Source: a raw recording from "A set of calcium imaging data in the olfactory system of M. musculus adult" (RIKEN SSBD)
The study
The dataset holds in vivo two-photon GCaMP recordings from several stages of the adult mouse olfactory system (sensory neurons, their axon terminals in glomeruli, mitral/tufted cells). The experiments compare activity during nasal airflow and during odors at several dilutions.

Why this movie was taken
It is one trial of a concentration series that also includes weaker butyric acid, 'Hex' and blank trials. A living, tracheotomized mouse expresses GCaMP3 in mitral/tufted cells (dendrites in glomeruli, inferred). Odor: butyric acid 1:100 (from the file label). Artificial sniffing is inferred, one cycle per 0.6 s. Stimulus times are not recorded; odor onset at about 55 s is inferred from sampled trials of the series, and its end is unknown. Both panels show the same 509 x 24 µm strip, 0.66 µm per pixel, enlarged 3x. Top: fluorescence (gray). Bottom: dF/F against the mean of 48-53 s; black no change, red +30%, yellow +80%, white +150% or more, blue -25%, cyan -50%. There are 207 frames, 0.106 s apart, each the mean of 3 scans, covering 48.0-69.8 s of a 73 s recording. There is no motion or bleaching correction; blur limits fine detail.

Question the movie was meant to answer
Does mitral/tufted cell calcium change during this trial and, if so, when, where along the strip and in which direction?

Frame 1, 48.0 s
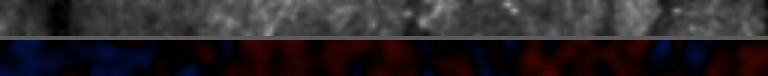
Mitral and tufted cells are the output neurons of the olfactory bulb, and this strip probably crosses several glomeruli where their apical dendrites branch into tufts. Each glomerulus normally gathers axons from sensory neurons sharing one receptor type. Their glutamate excites the tufts, while periglomerular and granule cells inhibit mitral/tufted cells, so an odor can raise or lower their activity. Airflow alone can also drive some sensory neurons, so the artificial sniffs, about 0.6 s apart, may already pace the circuit. GCaMP3 reports the resulting dendritic calcium, lagging behind the spikes and smoothing them. The trial probes how a relatively strong butyric acid stimulus changes this ongoing activity, glomerulus by glomerulus.

The network is now in its pre-odor state, about 7 s before the inferred onset. Resting GCaMP3 fluorescence fills a mottled neuropil with a few brighter spots, perhaps dendrites or small somata, and dark gaps that are probably vessels or spaces between glomeruli. Calcium signal lies slightly below the baseline mean near one end, around the broadest gap, and slightly above it in patches over much of the rest. These weak deviations fall within the baseline period itself; they could be spontaneous or sniff-linked activity, but noise or slight tissue movement could produce them too, and one frame cannot separate these.

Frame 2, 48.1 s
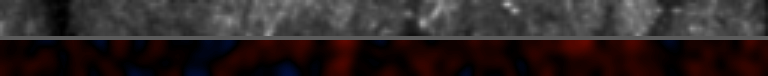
The mitral/tufted network remains in its pre-odor state, with no sustained calcium event yet. The stretch beyond the broad gap, about 4% below the baseline mean a tenth of a second ago, is now about 2% above it, while the weak rises elsewhere have shifted in position and a few patches have slipped slightly below. All of this stays within a small fraction of resting fluorescence.

A brief rise driven by the latest sniff could lift GCaMP3 signal this quickly, since the indicator rises faster than it decays. The change is largest in neuropil and smaller in the dark gap, where blur from its neighbors could carry some of it, and the tissue has not slid sideways measurably. Photon noise averaged over this area should be smaller, although a tiny focal shift remains possible. The low signal near that end was therefore not lasting inhibition of those dendrites. Linking such flicker to airflow would require it to recur about every 0.6 s in the same tufts.

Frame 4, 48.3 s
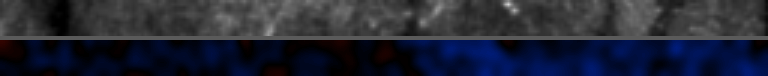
Mitral/tufted calcium signal drops below the baseline mean across the half of the strip away from the broad gap, while the other half stays close to baseline. Over about 0.2 s, mid-strip tufts, the pale neuropil between two dark clefts farther along and the neuropil beyond the farther cleft all go from a few percent above baseline to about 6% below. The bright spots and dark boundaries stay in place, so the tissue has not slid sideways.

These tufts may be between sniff-driven bouts of firing, with calcium being cleared as excitation wanes, or local inhibition may be briefly holding them down. The dip ends near a narrow dark cleft at mid-strip, beyond which the neuropil barely changes, so it follows a tissue border. That favors compartments with different input over one uniform shift of the whole field. A small uneven focal shift cannot be excluded; recovery and recurrence at the 0.6 s sniff interval would favor an airflow-linked cause.

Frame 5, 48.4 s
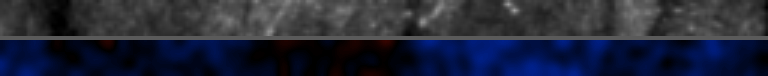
The mitral/tufted network is still in its pre-odor state, and the dip in calcium signal continues for a second frame. Mid-strip tufts deepen slightly, to about 8% below the baseline mean, while the pale compartment and the neuropil beyond its far cleft hold about 6% below. The stretch beyond the broad gap now falls too, from baseline to about 6% below, a tenth of a second or so after the others. Neuropil between the gap's neighbor and the mid-strip cleft stays at baseline.

Persistence over two frames makes pure photon noise a weak explanation for the broad dip. Because the fall is absent on one side of the mid-strip cleft and arrives late at the strip's far end, neighboring tufts may be at different points of a sniff-linked cycle, each clearing calcium on its own schedule. Uneven tissue movement could mimic this, and too little of a 0.6 s cycle has passed to decide.

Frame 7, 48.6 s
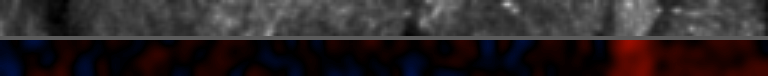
Mitral/tufted dendrites in one compartment, probably a single glomerulus, are the first to swing upward, before the inferred odor onset. Within a tenth of a second, GCaMP3 signal in the pale neuropil between two dark clefts jumps from about 6% below baseline to about 8% above it, then reaches about 11%. The rise fills the compartment and stops at the cleft facing mid-strip. Tufts beyond its other cleft follow weakly, and mid-strip tufts recover to baseline a frame or so later, with the strip's opposite end later still.

The fast, bordered rise suggests shared input to one glomerulus's tufts, most likely sensory axons driven by the latest sniff. It comes about half a second after that compartment's last weak high, close to one sniff. The staggered recovery suggests that the other tufts are going through the same cycle with different delays. A spontaneous burst is also possible. Movement explains the staggering and the sharp border less well, because the compartment's edges stay put. Repetition about every 0.6 s would support airflow drive.

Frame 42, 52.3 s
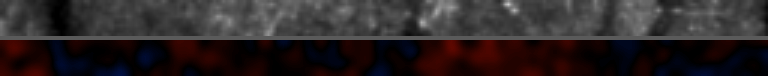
The mitral/tufted network is still in its pre-odor state, and its calcium rises and falls with each artificial sniff. From 48.6 to 52.3 s GCaMP3 signal crests every 0.6 s in mid-strip tufts, in the pale compartment, beyond its far cleft and past the broad gap, mostly swinging between about 5-10% above and below baseline. In the latest cycle mid-strip tufts go from about 8% above baseline to 6% below within 0.3 s and return by 52.3 s.

The pale compartment crests first, mid-strip tufts follow by about 0.07 s and the far end past the gap lags further. The rise at 48.6 s was one of these crests; later ones vary in size and are weak from 51 s on, only reaching baseline between deeper troughs. Sniff-driven sensory input followed by calcium clearance explains this best. In rats, nasal airflow alone gives some mitral/tufted cells a respiration-like rhythm (PMC3027679). Neuropil between the mid-strip cleft and the gap's neighbor hardly oscillates in the same plane, and the tissue does not slide, so movement of the whole field is an unlikely cause. Uneven focal movement could still add to it.

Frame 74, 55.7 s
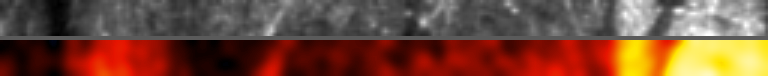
Two neighboring groups of mitral/tufted dendrites are now strongly excited, almost certainly by butyric acid. The sniff rhythm continues around baseline until 54.9 s. By 55.0 s GCaMP3 signal has jumped to about 45-50% in the pale compartment and in the neuropil beyond its far cleft, and by 55.1 s both are up about 90%, so odor probably arrived with a single sniff. The pale compartment peaks near 115% at 55.3 s and has already fallen to about 70% by 55.7 s, while its neighbor peaks near 130% at 55.5 s and eases only to about 105%. The faster fall suggests early adaptation or inhibition in the pale compartment. The response stops sharply at the cleft facing mid-strip while tissue borders hold still, so movement cannot explain it. Strong sensory input to one or two glomeruli probably drives it.

Much of the remaining strip rises by about 15-30%, peaking near 55.4-55.5 s; broad weak excitation or out-of-focus light could contribute. The neuropil beside the broad gap responds later: it stays at baseline until about 55.5 s and then reaches about 25% overall, more at its center, by 55.7 s within defined edges. It starts about one sniff after the early pair, which suggests weaker or slower input, or release from inhibition, but the rise must persist to confirm it.

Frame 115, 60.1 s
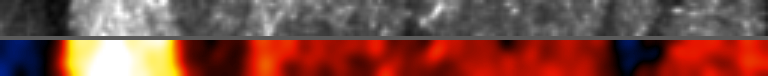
The odor response has moved from one set of mitral/tufted dendrites to another. The weak late rise beside the broad gap climbed in steps about a sniff apart, to about 45% near 55.9 s, 110% near 56.5 s and 130% by 57.0 s. It is now sustained and sharply bordered, its center near 150% above baseline at the crests, which confirms real excitation, probably within one glomerulus. Its calcium swings between about 90 and 130% every 0.6 s, so sniff-paced input probably still drives it. Mid-strip tufts peaked near 55% at 56.6 s and then settled into smaller sniff-paced crests.

The early responders have faded. The pale compartment returned to near baseline by 57.5 s and has been below it for most of each sniff since about 58.6 s, reaching a tenth below, which suggests reduced sensory drive, receptor adaptation or inhibition after strong excitation. Beyond the far cleft, signal also fell to baseline by 57.2 s and slightly below by 57.8 s, but new sniff-paced pulses appeared from 58.7 s and grew to nearly 40% by 60.0 s. These pulses crest when mid-strip tufts are low. The opposed timing, and the different fates of the two early groups, argue for separate glomeruli with their own sniff timing. A blank trial of the series also lifts both early groups, so airflow delivered with the stimulus may contribute to the pulses.

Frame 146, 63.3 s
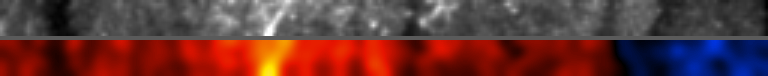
The strong odor response beside the broad gap has collapsed, while dendrites between it and the mid-strip cleft are now the most active. From about 61.4 s the former responder's crests fall sniff by sniff, from about 120% to 98, 64 and 40%, leaving about 15% now. In a blank and a 'Hex' trial of the same series, activity raised since 55 s also falls from about 61 s, so the odor flow probably ended near then. Loss of sensory drive is therefore the likeliest cause of the decline.

Its neighbors rise just as this happens. A branching process that is probably a mitral/tufted dendrite climbs from crests near 40% to about 110% at 63.0 s, and the surrounding neuropil reaches about 50-60% in step with each sniff. A late or odor-offset excitation, such as release from inhibition, could drive this; a focal shift may sharpen the branch.

Both early responders now stay below baseline, the pale compartment by about 5-10% and the neuropil beyond its far cleft by just over a tenth. The latter's pulses grew to nearly 50% at 61.3 s, then stopped within about two sniffs, leaving suppression with almost no sniff rhythm. The stretch past the broad gap has meanwhile risen from below baseline to nearly 20%, still paced by sniffs. These opposite changes argue against uniform signal loss or movement.

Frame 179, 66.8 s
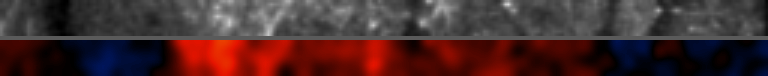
The bulb output network is partly returning to its pre-odor state, with one area still excited. Tufts beside the broad gap, the strongest responders at 60.1 s, reached baseline by about 64.5 s and now sit within a few percent of it, with almost no sniff rhythm. Loss of odor drive explains this; any lingering suppression is slight. Their neighbors toward mid-strip still rise to about 30-40% with each sniff, but the branching process has dropped from crests above 100% to about 40-55%.

The two early responders have mostly lost their sustained suppression, and sniff-paced activity has returned to them. The pale compartment crests about every 0.6 s, growing from about 5% at 64.7 s to 15% at 66.0 and 66.6 s, and each crest comes while mid-strip tufts are low or just beginning to rise, earlier in the cycle than before the odor. Beyond the far cleft, signal was flat about a tenth below baseline until 65.2 s; it now swings from a few percent below to about 10% above. Bright spots there dim and recover with their surroundings, as recovering calcium would produce, although a focal shift may exaggerate it. Renewed airflow-driven input after adaptation or inhibition wears off would account for both, so the crests look like part of the ordinary sniff response.

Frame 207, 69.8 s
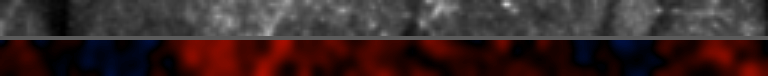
The bulb output network ends the sequence with sniff-paced activity restored and a residual odor effect. Tufts in the pale compartment crest with every sniff, at about 10-20% above baseline, and the crest near 69.5 s falls while mid-strip tufts are at their trough. They lead mid-strip by about 0.18 s, against about 0.07 s before the odor, and their swings are larger than then. Recurrence on every sniff favors airflow-driven input. The changed timing may mean that odor exposure altered sensory excitability or local inhibition; movement alone should not advance one compartment relative to its neighbor.

Dendrites beyond the far cleft have gone from swings around baseline to crests of about 20-30%, the largest near 69.0 s. Recovering excitability after suppression or renewed sniff drive could explain this. Small bright structures and the surrounding neuropil rise by similar proportions, so a focal change on a few structures is not needed.

Beside the broad gap, tufts remain only a few percent below baseline, too little to show lasting inhibition. Their neighbor toward mid-strip stays elevated, but its branching process weakens from crests near 40-45% to about 20% in the last sniff. Over the trial, the odor thus drove compartments up and down on different schedules.

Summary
Mitral and tufted cells carry the olfactory bulb's output. Sensory axons excite their apical tufts within glomeruli, local interneurons inhibit them, and GCaMP3 reports the resulting dendritic calcium with some lag. Before odor, several compartments rise and fall by about 5-10% every 0.6 s, with slightly different timing, probably because each artificial sniff drives them. Near 55.0 s tufts in the pale compartment and beyond its far cleft jump, reaching 115-130% by 55.5 s, then fall to baseline by about 57.5 s. Tufts beside the broad gap begin near 55.6 s, climb in sniff-sized steps to about 130% and hold a sniff-paced plateau until about 61.4 s, then step down to baseline by 64.5 s. As they decline, tufts toward mid-strip rise, including a branching process that peaks near 110% at 63.0 s. The pale compartment sinks below baseline from about 58.6 s. Its neighbor recovers sniff-paced pulses from 58.7 to 61.5 s, then goes flat about a tenth below baseline until 65.2 s. Both regain a sniff rhythm by the end.

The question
Mitral/tufted calcium clearly changes. It rises first in the two early compartments (55.0 s), then beside the broad gap (55.6 to about 64 s), weakly with each sniff at mid-strip, and late between the gap responder and the mid-strip cleft (strongest at 62-63 s). It falls below baseline in the pale compartment and later beyond its far cleft. In the blank trial the strong early jump, the gap response and the late rise are absent. However, both early compartments rise by about 10-20% from 55 to 61 s, so airflow or trace odor in the delivered stream contributes there. Blank and 'Hex' activity falls from about 61 s, so odor flow probably ended near then. Sharp borders, opposite changes and different sniff timing rule out movement as the main cause, but focus could affect the smallest decreases.

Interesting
1. Tufts beside the broad gap start about one sniff after the early pair at 1:100. At 1:300 they start about 0.7 s later still, and at 1:8100 they do not respond while the early pair does. Lower receptor sensitivity, with drive building over sniffs, fits well; moderate to high confidence, although each dilution is one trial. Image sensory axon terminals in the same glomeruli with airflow recorded.

2. Early responders go from strong excitation to suppression even at 1:8100, where few other tufts respond, and the pale compartment is not suppressed by 'Hex', which strongly excites its neighbors. This favors adaptation of its own input over lateral inhibition from the responders in view. In related imaging, suppressed mitral/tufted calcium usually accompanied reduced glutamate (PMC8059884). The pale compartment's rhythm then returns about 0.1 s earlier relative to mid-strip, as it does after both weaker butyric trials but not after the blank. Confidence is moderate. Image glutamate and calcium together, and block GABA receptors locally.

3. The branching process and its surroundings rise around the probable odor offset, strongly at 1:100 and 1:300, weakly at 1:8100 and not in the blank. An offset response by release from inhibition, or slow recruitment, could explain this. Confidence is moderate that the odor causes it, low for the mechanism. Vary odor duration, and label single cells to trace the process.

